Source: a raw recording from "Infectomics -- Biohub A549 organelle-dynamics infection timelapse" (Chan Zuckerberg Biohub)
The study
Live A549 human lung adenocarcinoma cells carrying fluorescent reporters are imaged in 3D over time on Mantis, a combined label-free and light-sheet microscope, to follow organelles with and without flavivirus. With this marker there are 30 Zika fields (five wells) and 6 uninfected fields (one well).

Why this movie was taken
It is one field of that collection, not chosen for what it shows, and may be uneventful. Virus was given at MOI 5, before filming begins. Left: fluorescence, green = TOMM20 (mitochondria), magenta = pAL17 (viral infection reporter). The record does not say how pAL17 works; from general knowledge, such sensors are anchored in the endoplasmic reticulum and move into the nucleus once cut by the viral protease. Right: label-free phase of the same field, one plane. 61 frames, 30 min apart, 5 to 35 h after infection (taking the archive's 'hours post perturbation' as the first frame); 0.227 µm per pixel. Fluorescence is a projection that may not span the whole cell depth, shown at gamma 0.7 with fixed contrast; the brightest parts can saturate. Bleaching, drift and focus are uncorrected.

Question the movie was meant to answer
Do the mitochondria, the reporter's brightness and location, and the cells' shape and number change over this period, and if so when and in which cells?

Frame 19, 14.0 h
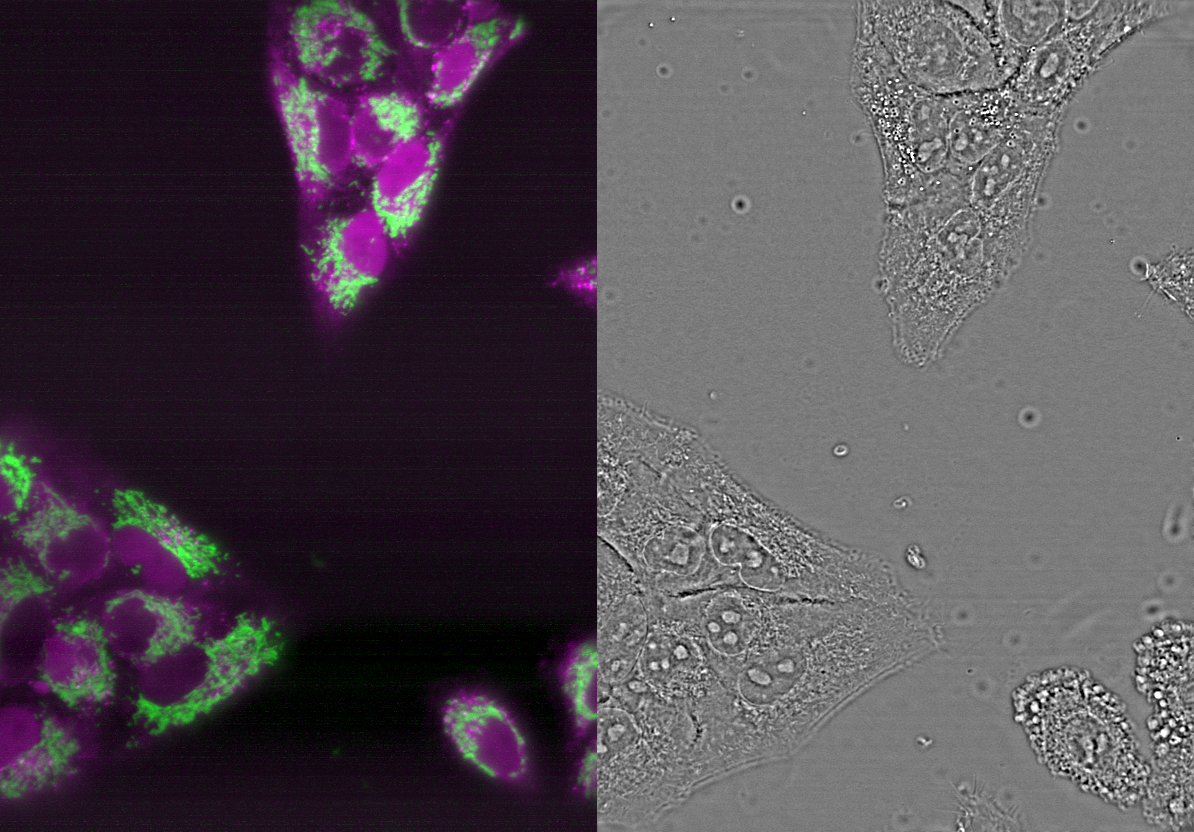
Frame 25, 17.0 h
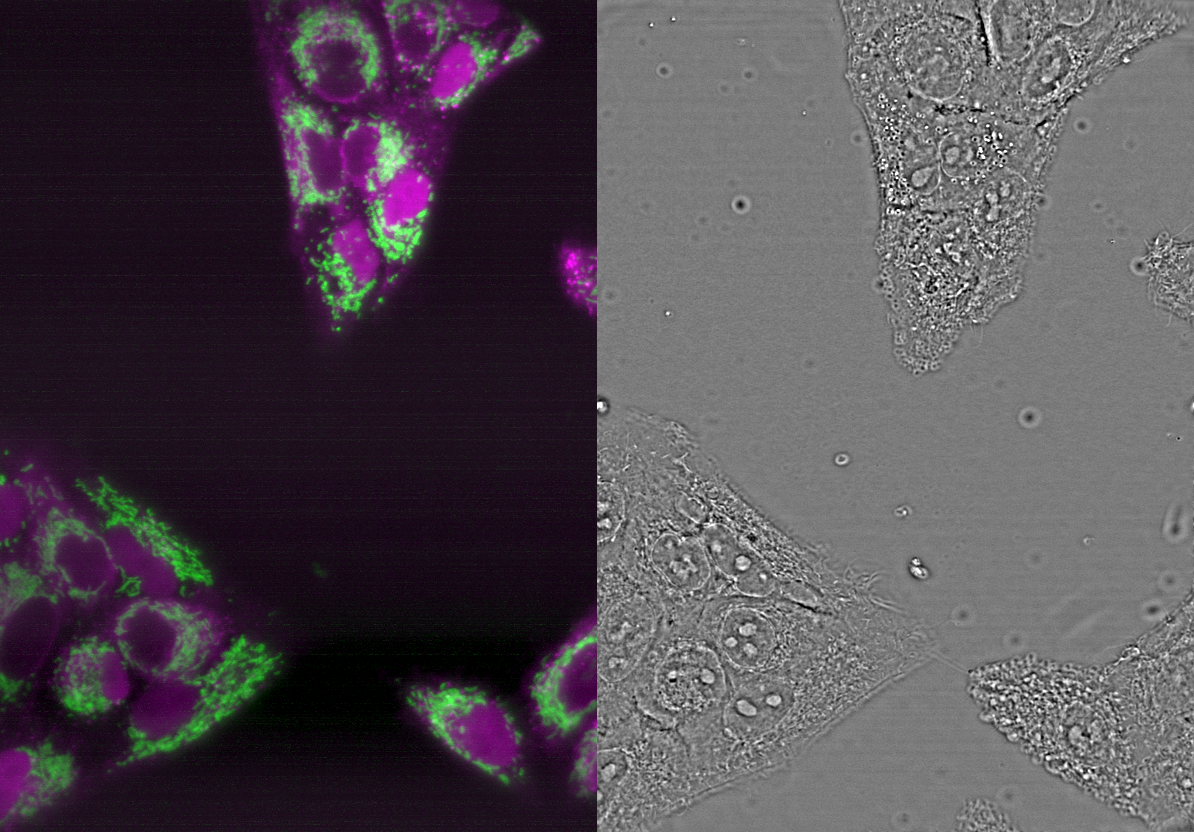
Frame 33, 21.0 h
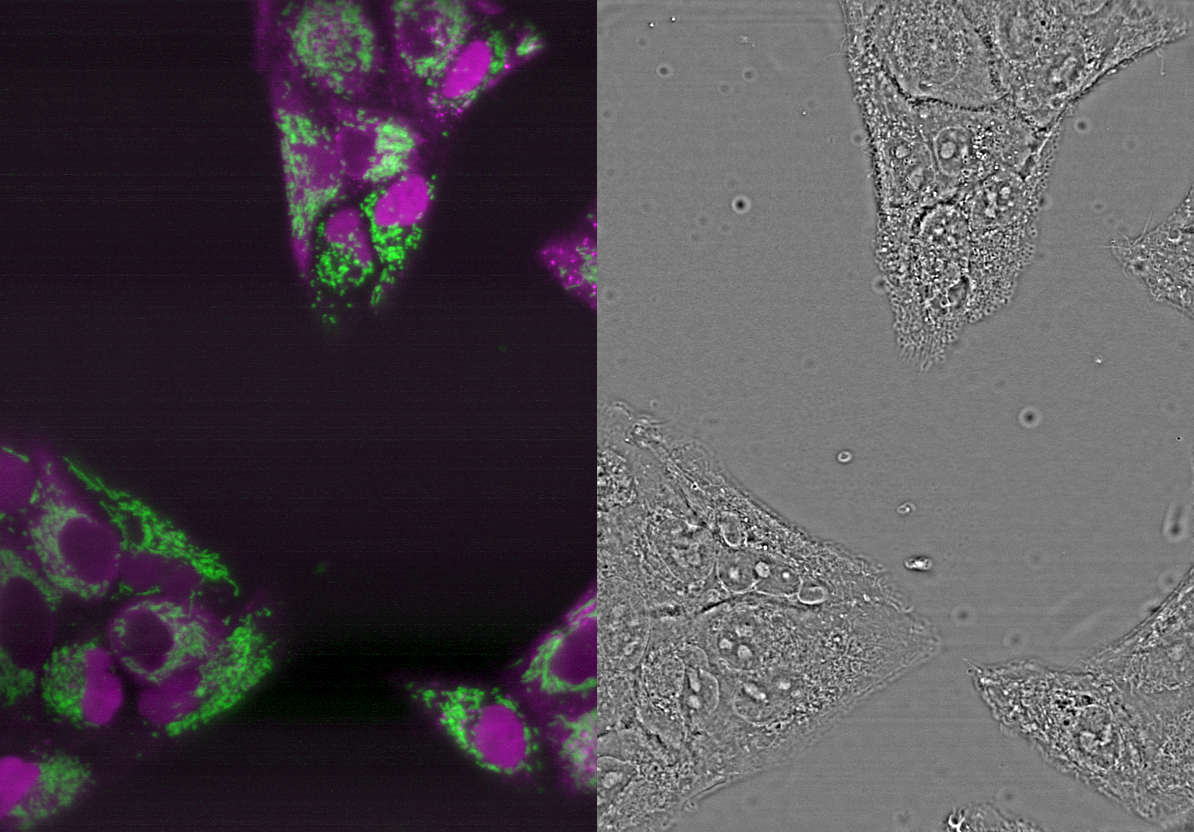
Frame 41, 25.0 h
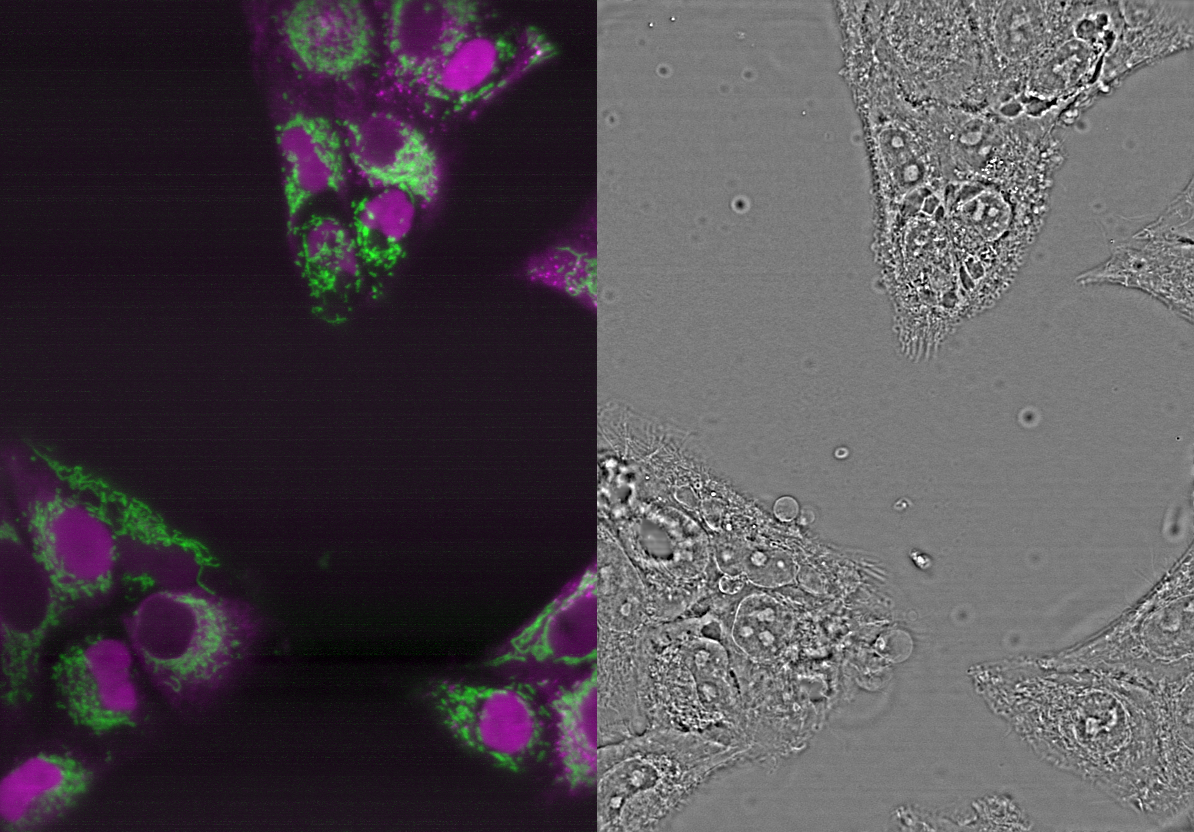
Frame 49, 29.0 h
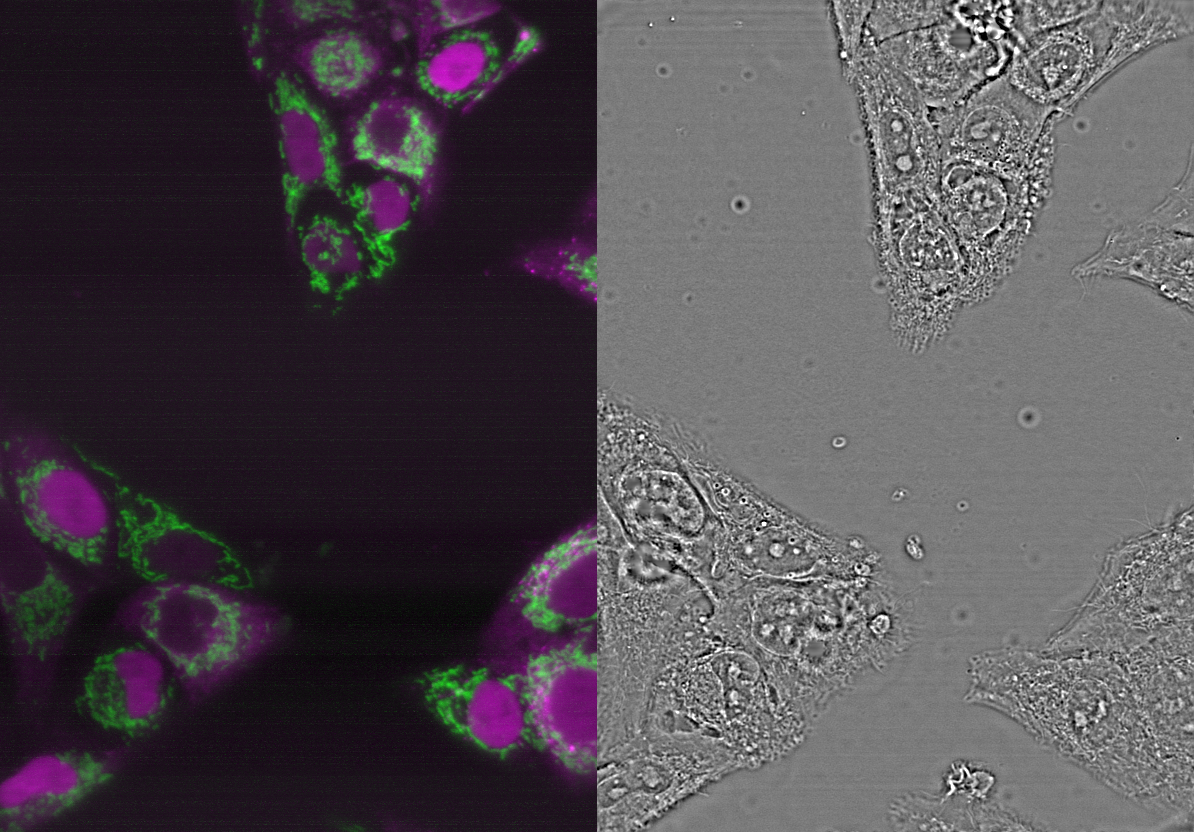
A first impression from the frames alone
Nuclear pAL17 falls again in survivors but stays high until death in cells that die. Seen: both tip-cell daughters, the flank cell of the second upper pair and the lower island's upper filled cell brighten in the nucleus, later dim, and are alive at 35 h. The near-edge cell, the far-edge cell, the cell across the gap and the crescent-nucleus cell keep clearly filled nuclei until they die. The lower-corner cell is an exception to the strict rule: it is filled and still alive at 35 h. Its continued brightness also argues against bleaching as the only cause of dimming. Inference: falling nuclear reporter may mark cells that restrict infection, lose protease activity or turn the reporter over faster, so the direction of change may predict fate better than peak level. The sample is small and the movie ends before all fates are known.

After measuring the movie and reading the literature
Fading infection signal not shown to predict survival
In some Zika-infected cells the infection reporter fills the nucleus and then fades, but when 45 such cells in five fields are compared at the same times, 4 of 12 fading cells and 6 of 23 others later died, so these data do not show that fading predicts survival.

The key test of cause, staining for viral RNA and protein, cannot be run on these movies. The prediction test could be run only on 45 cells, and it does not support the first reader's idea.

pAL17 starts as an ER-like and punctate signal, and during infection fills some nuclei while the cytoplasm darkens. The reader noticed that some filled nuclei later fade, and thought these cells live.

The fade is there. Three of four scored survivors in this movie fall to 12%, 24% and 39% of peak. The uninfected field kept 75% of its mean signal from 15 to 35 h, and one giant control cell 44%. The first two clearly exceed this; the third only just does. Across five infected fields 12 of 45 filled nuclei fell below 44%, with at least two in each field. The projection may not span the cells and bleaching is uncorrected, so single ratios are approximate.

The split by fate holds only in part. Three of four dying cells here stayed at 79-100% of peak. The crescent cell dimmed to 47% first, and the lower-corner cell stayed bright and lived. A fourth apparent fader, the lower island's upper cell, instead spilled nuclear signal into its cytoplasm.

Some numbers favour the reader. Eleven of 12 deep faders were alive at 35 h, and median end/peak is 0.49 in survivors against 0.82 in dying cells (p=0.011). But survivors have longer to fade. From a fixed time of 25 h, 4 of 12 falling cells and 6 of 23 others later died; from 20 h, 4 of 9 and 12 of 30. Other cut-offs agree (all p at least 0.69). Against same-field cells alive at the same moment, the ratio of a dying cell is unremarkable at 1 to 4 h before death (p=0.14-0.70). Recent slope is steeper 1 h before death (p=0.024), not at 2 or 3 h, and leans towards the reader at 4 h (p=0.115; 0.062 without edge cells). With so few deaths a moderate link in either direction remains possible (odds ratio roughly 0.3-6.5).

By inference, the fade is decay of reporter after its supply ends, with some bleaching. The nearest paper opened, McFadden and colleagues, used a similar sensor in Zika-infected A549 cells and says the nuclear signal weakens 'because of decreased expression or stability' (PMC5850402). The record has no paper. What is new is only a comparison with fate, and here it is null. It applies to nuclei filled by about 20 h in five fields, followed to 35 h.

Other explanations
Fading marks cells restricting infection, with a real survival gain: about 12%. For: the leanings above. Against: no matched or landmark test reaches p=0.05; C and A4 cell 2; T1 and T2 still have indented nuclei beside a round perinuclear body late (meaning inferred); no viral stain.

Fading is an early warning of death: about 5%. For: faster recent fall 1 h before death (0.33, p=0.014 pooled, 0.024 within field; 0.24, p=0.002 in the other fields). Against: 18 cells without edges give p=0.19, and it is gone by 2-4 h before death (0.45-0.64), so it looks like terminal shape, leak or focus change.

Bleaching alone: about 5%. Against: T1 and T2 fall well beyond control, and LC and B3 cells 8 and 9 show no net fall. F (0.39) and several others lie close to the giant-cell value (0.44), so bleaching could make up much of their fade.

Projection or focus: about 8% as main cause. The projection may miss cell depth and nuclei change shape; individual ratios may be affected. Smooth fades over 10 h or more beside steady nuclei argue against it for T1 and T2.

Nuclear leak: fits LU only, excluded from the counts.

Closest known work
PMC5850402 (opened, passages read) is nearest. Same: A549, Zika, protease-cut sensor moving to the nucleus, single-cell tracking to death. It says cells can be followed 'even if the nuclear signal subsequently weakens because of decreased expression or stability' (Movies S2, S3), so the fade is known. It reports over 50% dead within 16 h of translocation and very few survivors; here 26 of 45 were alive at 35 h, a shorter and differently selected follow-up. Left as new: only the comparison of fading with fate, which is null here; I did not find it in the passages read.

PMC9640912 (opened, passages read). Same sensor principle, dengue in U2OS; nuclear signal rises over 20 h. No later fall or fate in what was read.

PMC5225315 (not opened; search excerpt): dengue and Zika repress host translation, a possible reason for reduced supply. PMC10653888 (not opened; excerpt): translation arrest by its stress response followed DENV4 only, so this cause is uncertain.

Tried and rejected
My first draft kept 'nuclear reporter falls faster in the hours before death' as a lead. Testing earlier times removed it: the effect exists only 1 h before death. That draft also called the window about 4 h; it is 3 h, ending 1 h before the first dead frame.

Automatic linking of nuclei mixed filled and unfilled nuclei and broke tracks; replaced by hand seeds and template tracking checked on strips. Excluded: A4 cells 5 and 8 (fate unclear or edge), B4 cell 8 (track lost), A3 cell 6 (already dying), LU (leak). A3 cell 2 was re-tracked by hand and left out of risk-set and landmark tests of checks.

Limits: one observer scored fates knowing the traces; death frames carry about 1 frame error; seeds were mostly nuclei filled at 20 h, missing earlier deaths; cells within a field are not independent; many tests were run without correction; only one control field was opened. AUC of slope for later death: 0.54 (20 h) and 0.49 (25 h); in the main movie alone 1.00 (5 cells, p=0.20) and 0.67 (7 cells, p=0.63).

